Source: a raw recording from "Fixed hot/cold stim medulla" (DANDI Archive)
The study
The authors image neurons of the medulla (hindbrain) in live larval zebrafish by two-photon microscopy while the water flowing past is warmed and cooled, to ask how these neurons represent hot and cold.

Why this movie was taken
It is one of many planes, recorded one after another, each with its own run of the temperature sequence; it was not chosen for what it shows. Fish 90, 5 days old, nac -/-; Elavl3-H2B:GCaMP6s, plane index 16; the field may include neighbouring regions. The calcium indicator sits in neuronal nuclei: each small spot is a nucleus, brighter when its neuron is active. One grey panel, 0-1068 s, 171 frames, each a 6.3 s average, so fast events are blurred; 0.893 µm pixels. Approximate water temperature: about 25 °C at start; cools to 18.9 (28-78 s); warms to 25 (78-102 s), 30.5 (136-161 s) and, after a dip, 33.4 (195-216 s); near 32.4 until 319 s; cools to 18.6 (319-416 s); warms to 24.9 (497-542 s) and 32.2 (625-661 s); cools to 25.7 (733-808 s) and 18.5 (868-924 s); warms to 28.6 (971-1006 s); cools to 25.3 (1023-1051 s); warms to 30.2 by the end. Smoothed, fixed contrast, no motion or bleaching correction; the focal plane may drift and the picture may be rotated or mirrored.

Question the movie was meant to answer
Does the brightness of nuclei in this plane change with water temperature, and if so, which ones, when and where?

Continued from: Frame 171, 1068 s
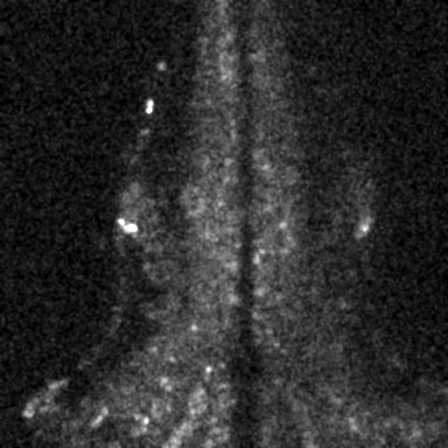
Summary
Nuclear GCaMP6s, which lags firing by seconds, shows two repeatable hindbrain responses. In strong heat, broad-end neurons and the lateral tip brightened: the cluster's side rose to about twice its cold level at 214-251 s and about 1.75 times at 716-742 s, with a smaller rise on the other side, and both fell as water cooled. During the first hot hold the signal sank while temperature was constant, suggesting adaptation; in the second it kept climbing. After rewarming from cold, neurons beside the midline, at the broad end and toward the narrow end became active together from about 107-126, 553-565 and 1012-1030 s. The first merged into the heat response; the second lasted about a minute at steady 25 °C; the third stayed above half its peak for 35-40 s. Cold left the plane quietest, apart from brief broad-end rises of about 10-20% late in each cooling. The brain also moved in depth, notably near 214-220 and 735-741 s, partly in step with temperature, so much single-cell flicker is refocusing. Swimming was not recorded.

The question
Yes, at the level of groups. Broad-end brightness follows temperature (correlation about 0.8), strongest on the cluster's side and at its lateral tip. Focus alone is unlikely: hot frames remain about 1.5 times brighter than cool frames with similar peripheral landmarks, and three other planes of this fish, each with its own run, also brighten in heat. It is not a pure temperature readout: near 25 °C the columns are about 40% brighter after cold (560-605 s) than after heat (815-865 s). That rewarming response recurs in plane 14 but is weak or absent in planes 9 and 10. No sustained cold-active group appears here, although clusters in a plane from another fish are bright in cold. Single nuclei cannot be tracked securely through the depth changes, and the ganglion cell does not follow temperature level.

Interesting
1. Recruitment outlasts rewarming and then fades. It could be a brainstem arousal or swim-generating state released by recovery from cold. Fairly sure the recruitment is real, since a neighbouring plane repeats it; unsure of its cause. Test with tail tracking, paralysis with motor-nerve recording, and volumetric imaging across varied rewarming speeds.

2. Broad-end neurons rise in both heatings but decline during one hot hold and climb during the other. They may combine heat drive with adaptation, thermal history or behaviour. In other work, larval zebrafish brains contain neurons that jointly encode temperature and swimming [PMC12151342]. Moderately sure of the rise, unsure of its time course because of depth drift. Test with long heat holds, a calcium-insensitive red nuclear label and swim recording.

3. A ganglion cell brightens at 999 s, before central recruitment, and the pair again by 1068 s. These may be sensory neurons responding to temperature change, but the cell was bright in many phases and partly follows focus. Low confidence. Test with a sensory-neuron marker and ablation.

